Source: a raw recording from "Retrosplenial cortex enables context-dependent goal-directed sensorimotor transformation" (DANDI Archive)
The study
Thirsty head-fixed mice learn to lick for water within 1 s of a 3 ms deflection of one whisker, but only during one of two background noises; licking after a 10 ms tone is always rewarded. The left dorsal cortex is imaged through the cleared skull to ask how context changes activity from sensation to movement.

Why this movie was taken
One of many sessions, not chosen for its content; a calcium-insensitive control. Awake female mouse PB198; marker tdTomato (line inferred; the raw file says jRGECO1a), so changes reflect blood, movement or stray light, not calcium. One widefield panel of dF/F, no single cells; black -4.5%, white +5.0%, relative to each pixel's 25th percentile in the clip. Anterior right, lateral up, midline along the bottom (possibly rotated or mirrored); the top right corner is outside the brain and can flicker with movement. 27.8 µm pixels, enlarged 2x; 200 frames, 0-29.85 s, each averaging 15 raw frames (0.15 s), lightly smoothed; no haemodynamic, motion or bleaching correction by the compilers. Pink noise (whisker not rewarded). Events: 2.9 s whisker deflection, no lick response; tones at 11.8 and 26.3 s, first licks ~12.3 and ~26.8 s, both with water. Other movements are not listed. No laser is listed.

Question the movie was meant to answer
Without a calcium signal, does brightness change around stimuli, licking or at other times, and where and how fast?

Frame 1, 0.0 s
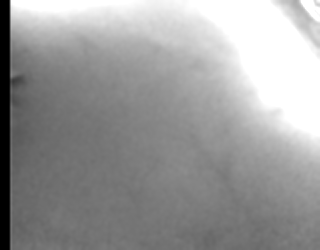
The left dorsal cortex of an awake, thirsty mouse is seen here as a sheet of tissue and blood, from midline to lateral margin. Whisker signals normally reach barrel cortex within tens of milliseconds, and frontal and motor areas help turn sensation into licking. tdTomato cannot report that spiking, because its fluorescence does not depend on calcium. Haemoglobin absorbs its excitation and emission light, so when active neurons, astrocytes and vessel mural cells drive arteriole dilation, the added blood should dim the cortex, typically over one to a few seconds. Brain or face movement can change brightness faster. The session tests how large such signals are around an unrewarded whisker deflection and two rewarded tones with licking.

At the start, 2.9 s before the deflection, most of the medial and central cortex sits near its own low-quartile baseline, evenly, with no patch marking a sensory or motor area. The lateral and anterolateral margins instead exceed +5%, grading smoothly into the cortex and continuing toward the region outside the brain. That pattern fits a shifted head or face, or stray light, better than local blood flow, probably an unlisted movement; a single frame cannot settle it.

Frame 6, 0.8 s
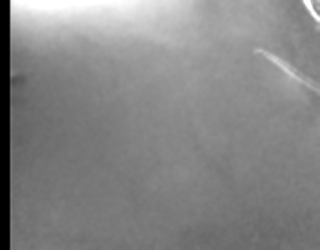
The mouse has probably just ended a movement of its face, or of something lit beside the brain, since the anterolateral cortex loses its excess brightness with no listed event. The excess first spreads slightly by 0.15 s, then shrinks from about 0.3 s and has collapsed outward by 0.75 s, where tissue that exceeded +5% is left near +1%. Arteriole dilation could dim tissue by adding haemoglobin, but a loss of at least 4% in under half a second, retreating toward the outside of the brain, does not resemble blood filling a cortical area.

A thin bright line stays in place as the glow fades, probably a fixed edge of the preparation or a hair still catching light. The posterior lateral margin remains above +5%, so the two bright zones are not controlled together. Medial and central cortex changes little and shows no obvious displacement, making local stray light likelier than the whole-head shift I suggested earlier. In a calcium-sensitive movie, this decay could pass for falling frontal activity.

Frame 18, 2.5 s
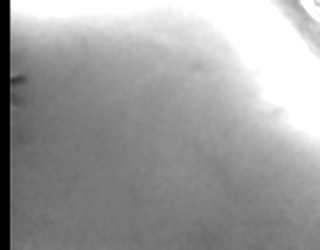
The mouse is probably still making brief face or head movements before any stimulus, because the anterolateral cortex swings in both directions. It exceeds +5% at about 1.7 s, falls through baseline by 2.0 s to a patch below -4.5% at 2.1 s, is back above baseline by 2.3 s and exceeds +5% again at 2.5 s. Arterioles need roughly a second or more to dilate and recover, so blood volume cannot easily drive this reversal of nearly 10%, and tdTomato excludes a calcium transient. A moving face or jaw that first shades and then lights the skull edge fits better.

During the brief darkening the posterior corner near the midline gains about 1% and medial cortex about 0.4%, so opposite ends of the field move in opposite directions without any tone or lick. The posterior lateral margin stays bright throughout and does not dip with the anterolateral cortex, which supports separate control. Faint vessel-like lines and a dark mark at the posterior edge vary in contrast, hinting at small brain or head shifts too. The coming deflection will therefore fall on an unstable lateral signal.

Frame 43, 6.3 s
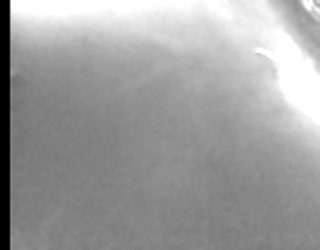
The whisker deflection at 2.9 s leaves no separable mark on barrel cortex. By 3.1 s the anterolateral glow has collapsed, but it fell just as abruptly before any stimulus, so the timing does not make this a whisker response. tdTomato would not show barrel cortex spiking even if it occurred, and barrel cortex keeps step with its medial neighbours to within about 0.2%.

The branching veins do darken slightly in the frame containing the deflection, and again at 3.3 s, as medial cortex dips by about 0.3-0.4% each time. A dip of the same size came at 0.5 s without a stimulus, and stimulus-evoked blood inflow should build over a second or more, so breathing, movement or venous pressure is likelier than a response.

The glow returns by 3.4 s, shrinks until 4.5 s, peaks near 4.9 s and then partly recedes, while the thin line keeps its place. This favours intermittent light from a moving face over tissue displacement. Medial and posterior cortex brightens broadly by roughly 0.8% from 3.3 to 4.5 s and largely stays so, even when the glow is low. Less haemoglobin absorption or a small brain shift could explain that; whisking or another unlisted movement may have contributed.

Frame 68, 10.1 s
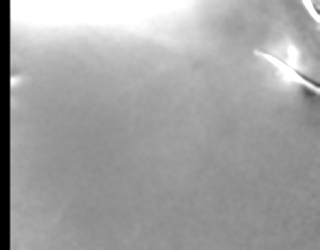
The medial and posterior cortex probably undergoes a spontaneous swing in blood content, since no listed stimulus or lick falls here. It dims by 6.9 s, is lowest at about 7.2 s, then brightens by roughly 1-1.5% to 8.9 s and holds most of that until about 9.6 s. That pace suits changing vessel tone. Fine lines, probably surface vessels, look dark in the dim phase and pale in the bright one, as expected if haemoglobin first absorbs more light, then less. Small tissue shifts could mimic this.

The anterolateral glow behaves independently: it shrinks by 8.9 s, gives way to a small darkened patch at 9.0 s, then reaches its widest extent here at about 9.4 s and has mostly receded by 10.1 s. Such reversals within half a second are too fast for arterioles and again fit a moving face, which can darken this margin as well as light it. At 10.1 s the thin line gains a dark border and the posterior mark flips from dark to bright, suggesting slight displacement too and weakening the vessel reading of that mark. The coming tone therefore meets an unsettled baseline.

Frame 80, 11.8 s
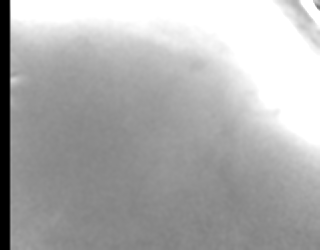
The brain's surface vessels probably fill or shift in the last seconds before the tone. Medial cortex loses about 0.7% between 10.1 and 10.4 s and roughly 1% by 10.9 s, when branching lines, shaped like pial vessels, stand out dark. They lack obvious bright partners, which favours more blood absorption over simple sideways motion. Yet the lines weaken by 11.3 s, partly return at 11.6 s and are almost gone at 11.8 s, too quick for arteriole tone alone. Breathing- or movement-driven venous pressure or focus changes may contribute, so my slow vessel-tone reading was too simple. The thin line's dark border changes sides, supporting some displacement.

The anterolateral glow then expands about sixfold, and it is already nearly full in the 0.15 s frame beginning at 11.7 s, so it probably starts before the tone rather than in answer to it. Startle-like movements can follow a sound within 50 ms (PMC9905016), which leaves a fast reflex barely possible, but similar flashes occurred unprompted and coincidence is likelier. The medial rebound could partly be scattered light from this flash.

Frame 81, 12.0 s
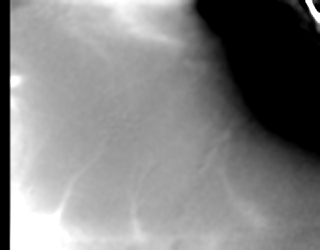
The mouse has probably begun a strong face or body movement toward licking: within one 0.15 s frame, just after the tone and about 0.3 s before the first lick, the anterolateral margin falls from above +5% to below -4.5%. No arteriole could dilate that fast, and the loss grades into frontal cortex from outside the brain, so a moving face or jaw probably shades or redirects light there. A sound-triggered movement is likelier than coincidence for this much larger step, though one trial cannot prove it.

The posterior corner near the midline rises to about +5%, medial cortex brightens by roughly 1%, and branching vessels turn bright, strengthening toward the midline as if draining to the sagittal sinus. An oblique streak and fine texture in central cortex already show bright edges beside dark ones, the sign of a shifted brain; licking and other jaw movements are strong drivers of brain motion (PMC12119086). The veins themselves lack clear dark partners. Midline draining veins can lose blood early at locomotion onset (PMC11931294), so a brief venous emptying may add to the shift. With a calcium indicator, this could pass for frontal suppression and posterior activation before licking.

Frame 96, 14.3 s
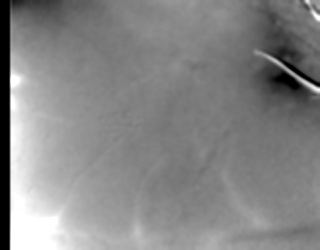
The mouse is probably licking and swallowing water, keeping its face or jaw in a new position for about 2 s. From before the first lick until about 14.0 s, the anterolateral cortex stays below -4.5%, and the posterior lateral margin, bright at 12.0 s, joins it by 12.2 s. Both largely recover by 14.3 s, while the posterior corner near the midline still exceeds +5%. Arterioles could sustain dimming this long, but not produce its near-instant onset or its continuity with tissue outside the brain.

The brain itself probably shifts, too. Relief-like texture is strong at 12.6-12.9 s, when a posterior mark flips from bright to dark for one frame; it vanishes near 13.4 s, returns, and by 14.0 s has reversed, so edges that were bright become dark. Blood cannot invert texture this way, whereas tissue moving to the other side of its resting position can.

The veins are palest between 12.2 and 12.8 s and fade by 13.5 s. Central cortex loses its gain by 12.3 s, but medial cortex stays about 1-2% up until 12.8 s before falling, so slower tone-evoked hyperaemia could be hidden. With a calcium indicator, this could pass for sustained frontal suppression during licking.

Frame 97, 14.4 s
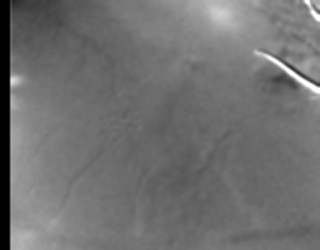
The mouse has probably just let its head or jaw relax from the licking posture, about 2 s after the first lick, because both ends of the cortex swing back toward baseline within one 0.15 s frame. The posterior corner near the midline drops from about +5% to +1.6%, while the dark anterolateral patch beside the thin line shrinks and lightens. Opposite changes at opposite ends suggest a shared tilt, focus or lighting change rather than local blood flow.

Vessels near the midline lose contrast, and one posterior vessel turns dark, so venous refilling as straining ends could contribute; the persisting relief-like texture still favours displacement. Medial cortex dims by roughly 1-1.5%, one of the largest single-frame steps in the recording so far. Functional hyperaemia could be expected at this delay, but it should build gradually, not step down with the posterior glow. A small lateral spot brightens separately, probably stray light.

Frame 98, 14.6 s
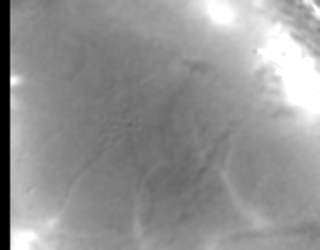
The mouse has probably made another face or jaw movement about 2.3 s after the first lick, so my reading of a relaxing posture at 14.4 s was premature. Within one 0.15 s frame the anterolateral cortex jumps from slightly below baseline to above +5%, swallowing the thin line. The lateral spot also saturates and the posterior corner near the midline brightens again. Both ends now rise together, which weakens a simple tilt and favours added light, perhaps with some displacement.

Medial cortex gains roughly 1%, and branching vessels, probably veins draining toward the midline, turn pale again. Such fast reversals are beyond arteriole tone. Vessels are normally dim because haemoglobin absorbs light, so a little stray or defocused light would raise their dF/F more than that of neighbouring tissue; brief venous emptying remains possible. Reward-related hyperaemia should dim the cortex, so any present is masked. With a calcium indicator, this could pass for a frontal burst after reward.

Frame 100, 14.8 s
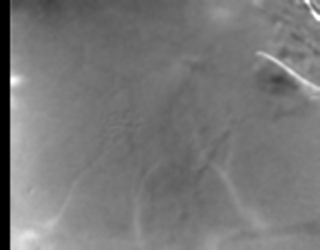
The mouse is probably completing the brief face or jaw movement seen at 14.6 s, about 2.5 s after the first lick. The anterolateral cortex loses its glow in two 0.15 s steps, leaving the thin line bright beside a dark patch that resembles the state at 14.4 s. The lateral spot fades too. The posterior corner near the midline instead brightens further at 14.7 s before falling, while the far posterolateral margin darkens, so one shared light change cannot explain everything; a small tilt or a second light path may contribute.

Medial cortex follows the posterior corner rather than the glow: it gains about 0.3% in the first step, as the glow is already shrinking, then loses about 0.6% in the second. The branching vessels near the midline stay pale after the anterolateral glow has gone, which weakens my suggestion that its stray light made them pale. Displacement, focus change or reduced venous blood fits better, and the persisting relief-like texture favours the first two. Reward-related hyperaemia could add to the final dimming, but a step within 0.15 s is too abrupt to attribute to arterioles.

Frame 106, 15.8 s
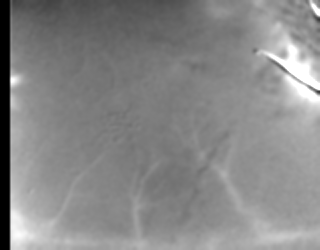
The mouse probably makes another face or jaw movement about 2.9 s after its first lick, then largely holds it. The dark anterolateral patch is already fading at 15.0 s, and by 15.2 s the cortex margin exceeds +5%. This glow lasts through 15.8 s, while dark edging along the thin line sharpens, weakens and returns, suggesting small displacements too.

Medial cortex follows a different course: it dims slightly until about 15.2-15.3 s, then brightens by roughly 1% over half a second. The posterior corner also fades and recovers, and a pale band extends along the midline, probably near the sagittal sinus. The branching vessels stay pale throughout, despite the anterolateral switch, so stray light there does not control them.

Less venous blood is possible. My earlier notes treated hyperaemia only as dimming; more oxygenated blood in draining veins absorbs less red emission and could also lighten them. But their paling began around licking, and displacement or defocus remains plausible.

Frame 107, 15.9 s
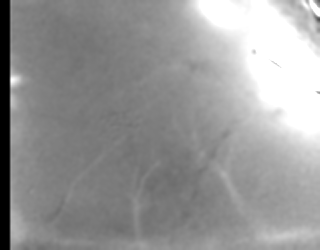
The mouse has probably made another abrupt face or jaw movement, about 3.6 s after its first lick, so the posture I thought it was holding did not last. Within one 0.15 s frame, the anterolateral cortex brightens above +5% over a far larger area, almost swallowing the thin line and fading gradually into frontal cortex. tdTomato rules out a calcium burst, and blood volume could hardly change this fast, so added light from beside the brain remains likelier.

The far posterolateral margin also lightens, but the posterior corner near the midline dims by about 2.5%, and the nearby vessel turns partly dark beside a pale edge. That pairing suggests slight displacement as well as light.

The other branching vessels stay pale, only slightly fainter, while a dark oblique streak crossing one of them persists. The same streak was bright during licking and turned dark near 14.0 s, together with the surrounding relief-like texture, so much of its contrast probably reflects where the brain sits. If an artery runs there, dilation with better-oxygenated veins could still add to it. Medial cortex loses up to about 0.4%.

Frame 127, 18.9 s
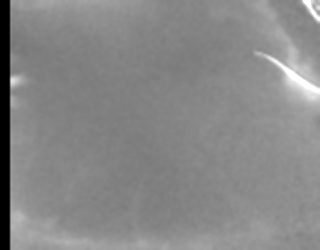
The cortical veins are probably returning to their usual blood content or oxygenation as the mouse settles after drinking, but they do so from a last abrupt step. Within one 0.15 s frame, by 16.1 s, the posterior vein turns fully pale, the midline band near the sagittal sinus brightens and medial cortex gains about 1%, faster than arteriole tone allows and so probably a movement or a quick change in venous pressure. The veins are palest at 16.1-16.2 s, nearly 4 s after the first lick, then fade over about 2.7 s, almost merging with the surrounding tissue by 18.9 s.

The relief-like texture flattens by about 17 s, before the veins have finished fading. That gradual decline therefore suits blood better than the displacement I favoured around licking, although slow settling of focus could mimic it. The dark oblique streak weakens more slowly than the texture and is gone by 18.0 s, so a dilated artery narrowing again remains possible. Medial cortex loses roughly 1% by 17.1 s.

The anterolateral glow shrinks until 17.9 s, flares at about 18.2 s and nearly vanishes at 18.9 s. The veins keep fading through that flare, so facial light and this vascular-looking signal remain separable.

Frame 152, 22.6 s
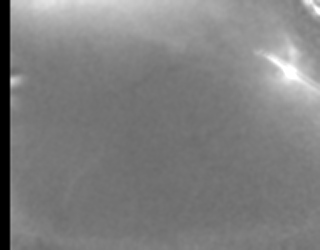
The mouse probably keeps making small face or jaw movements although it is not responding to any cue, because the anterolateral cortex repeatedly turns dark as well as bright. After the glow of 18.8 s it drops about 2-4% below baseline at 19.1-19.2, 20.3, 21.3 and 22.4-22.5 s, reaching below -4.5% beside the thin line at 21.3 s, with a strong flare at 19.5-19.7 s between the first two. Each dip lasts 0.15-0.3 s, too short for arterioles. Brief darkening of this margin is therefore not specific to tones or drinking, although nothing here lasts as long or spreads as far as it did during licking.

The surface veins still vary, but only by about 0.1-0.2%: the posterior branch is clearer at 19.4 s, almost lost at 20.1 s, pale again at 20.9 s, fainter at 21.9 s and paler at 22.1 s. These changes hardly follow the anterolateral swings, so the face need not drive them; breathing, venous pressure, or small brain or focus shifts are possible.

Medial cortex dims by roughly 0.5% between 22.1 and 22.6 s as the midline band fades, perhaps because blood absorbs more light. The posterior lateral margin instead brightens over several seconds, probably through a slower posture or lighting change.

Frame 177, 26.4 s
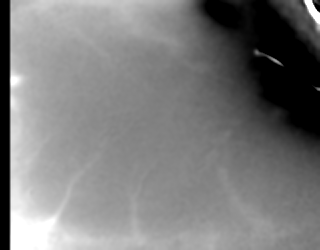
The mouse has probably begun the same movement toward drinking that it made after the first tone. By 26.4 s, about 0.1 s after the second tone and 0.4 s before the first lick, the anterolateral cortex is below -4.5%, the posterior corner near the midline has risen to about +5%, and three branching veins are pale again. This recurrence strengthens a tone-linked movement over coincidence.

Beforehand, the anterolateral glow flared at 22.8-23.0 and 24.5 s, and between them, at 24.0 s, a patch beside the thin line fell below -4.5% for one 0.15 s frame without any cue. The darkening after the tone is far wider and comes with the posterior and venous changes, which sets it apart. Medial cortex was dimmest around 24.3-25.2 s, when a posterior vessel looked dark. It lightened by about 0.3% at 25.8 s but was back near baseline by 26.0 s, so it was not clearly rising before the tone; most of its 1% gain appears in the single frame at 26.4 s.

Oxygenated blood from tone-evoked hyperaemia could not reach the veins so soon, which weakens that explanation for their initial paling; displacement, defocus or venous pressure fits better. Because this pattern repeats with the tone, averaging trials could preserve it as apparent frontal suppression before licking.

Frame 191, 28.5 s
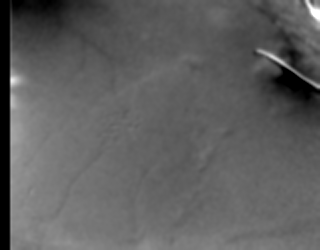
The mouse is probably licking and swallowing its second drink, then releasing most of that posture sooner than after the first tone. By 26.7 s, just before first lick, the below -4.5% zone has swept over lateral and anterior cortex while the posterior corner exceeds +5% and the midline band gains almost 4%. This pattern holds until about 27.6 s, and the wide darkening is largely gone by 28.1-28.2 s, although a patch beside the thin line stays below -4.5% to 28.5 s. Its reach across many functional areas and opposite sign at opposite ends suggest tilt or redirected light, not local blood flow.

The midline brightness extends outward in points along the draining veins, which are pale from 26.6 to 27.5 s. Reduced blood in veins and sinus fits; so would light added to normally dark vessels. The relief-like texture reverses near 27.8 s, its bright edges becoming dark, as it did while the first posture ended. The brain therefore probably moves through its resting position each time licking stops.

At 28.4 s medial cortex drops roughly 1.3% within one 0.15 s frame and the posterior vein turns dark. Refilling or hyperaemia 2 s after the tone may contribute, but such a fast step favours posture release.

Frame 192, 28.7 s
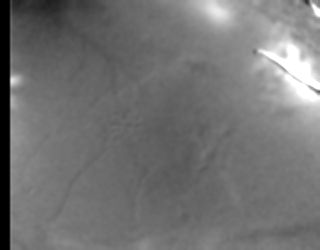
The mouse has probably made another quick face or jaw movement about 1.9 s after its first lick, as its licking posture ends. Within one 0.15 s frame the anterolateral cortex beside the thin line flips from below -4.5% to above +5%, and the separate lateral spot brightens with it. A swing of nearly 10% is far too fast for arterioles. The same pair flared about 2.3 s after the first lick of the earlier drink, so a repeated post-drinking movement is plausible, though unprompted flares make two examples weak evidence.

This time the posterior vein stays dark and the posterior margin dims slightly, whereas at 14.6 s the veins paled and the posterior corner brightened. Anterolateral light therefore need not change vein contrast, which further weakens my 14.6 s stray-light explanation. The thin line's new dark edge suggests slight displacement too.

Central cortex is faintly dim, compatible with reward-related blood inflow, but the difference is too small to assign. With a calcium indicator, this flare could pass for a frontal burst after reward.

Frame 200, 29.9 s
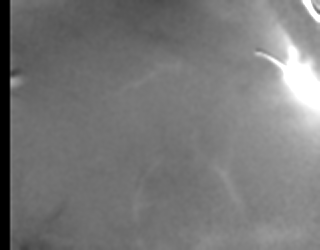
The posterior draining veins probably refill with blood briefly as the drinking posture ends, about 2 s after first lick. Within 0.15 s, by 28.8 s, most of the cortex dims by roughly 1-1.5% and the posterior vein turns strongly dark. The posterior corner near the midline falls by 4%, the reverse of its brightness during licking, while the posterolateral margin darkens again as it did then. A middle branch darkens weakly and the most anterior one keeps about the contrast of its surroundings, so this is regional rather than a filling of every vein. The relief-like texture is fading by 29.1 s while the posterior vein stays dark without a clear bright partner, favouring added venous blood over displacement alone; tilt or focus change remains possible.

The dimming is deepest at 29.0 s and recovers within about 0.6 s, and by 29.7 s the middle and anterior branches are pale again. Functional hyperaemia should build and fade more slowly, so the faint central dimming I linked to blood inflow at 28.7 s now looks less like it. The anterolateral glow surges only by 29.1 s and then recedes, separately from the veins. Without any calcium signal, movement, light and probably venous blood thus changed brightness by 1% to over 5%, within fractions of a second.

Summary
In awake cortex, neurons, glia and vessels jointly set blood supply, and haemoglobin absorbs light. tdTomato does not report calcium, so this movie shows blood, movement and stray light. From 0 to 10 s the anterolateral margin flashed repeatedly without a listed event, and briefly darkened at 2.1 and 9.0 s, probably from face movement, while medial cortex drifted by about 1-1.5%. The whisker deflection at 2.9 s left no separable response. Just after the 11.8 s tone and before the first lick, the anterolateral margin fell from above +5% to below -4.5%, the posterior corner brightened and midline-draining vessels, probably veins, turned pale. The wide darkening lasted about 2 s, and relief-like texture reversed as it ended, so the brain probably shifted. The veins were palest at 16.1-16.2 s and faded by 18.9 s, varying only weakly until 22.6 s. The anterolateral margin darkened briefly several more times without a tone. The second tone, at 26.3 s, was followed by a similar sequence, including the texture reversal. At 28.8 s most of the cortex dimmed by 1-1.5% and the posterior vein darkened, recovering within about 0.6 s. By 29.9 s two medial branches were pale.

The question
Yes, brightness changes without a calcium signal; the movie answers this clearly for movement and licking, but only partly for causes and stimuli. Anterolateral swings exceed 5% within 0.15-0.3 s, both unprompted (2.1, 9.4, 24.0 s) and around licking (12.0, 14.6, 26.4, 28.7 s). Medial cortex changes by roughly 1-2%, sometimes by more than 1% in one 0.15 s frame and sometimes over seconds. What sets the tone trials apart is not anterolateral darkening as such but its width, its 1.5-2 s duration and the opposite brightening near the posterior midline. After both tones this begins before the first lick, so it could mimic frontal suppression and posterior activation; another control mouse in the same task also loses anterolateral brightness before licking. The flash at the first tone was already under way at 11.7 s and was probably not an answer to it. The single deflection shows nothing separable in barrel cortex, but cannot exclude a small response. Blood, displacement and light cannot be fully separated, nor can averaged trial size be judged.

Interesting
1. Veins pale around drinking and fade for seconds afterwards, then the posterior one darkens at 28.8 s. Midline draining veins lose haemoglobin early at locomotion onset in other mice (PMC11931294), so movement may empty them here, or oxygenation may change. Confidence is moderate that blood contributes, low about the mechanism, because displacement and defocus remain possible. Two-wavelength reflectance, motion registration and respiration recording could separate these.

2. An oblique streak and nearby texture are bright-edged during both drinks and reverse near 14.0 and 27.8 s. The brain probably moves to one side of its resting position during licking and to the other as licking ends; jaw movements are known to move the brain (PMC12119086). Confidence is moderate. The streak's dark phase outlasts the texture until 18.0 s, which leaves room for a dilated artery, at low confidence. Raw-image registration and two-photon arteriole diameter would test these.

3. The anterolateral margin darkens briefly at 2.1, 9.0, 19.2, 20.3, 21.3, 22.5 and 24.0 s without a tone, and at 2.1 s the posterior corner brightens slightly. These may be small versions of the movement made toward the spout. Confidence is low, since no face video is available; jaw and tongue video aligned with these frames would show it.

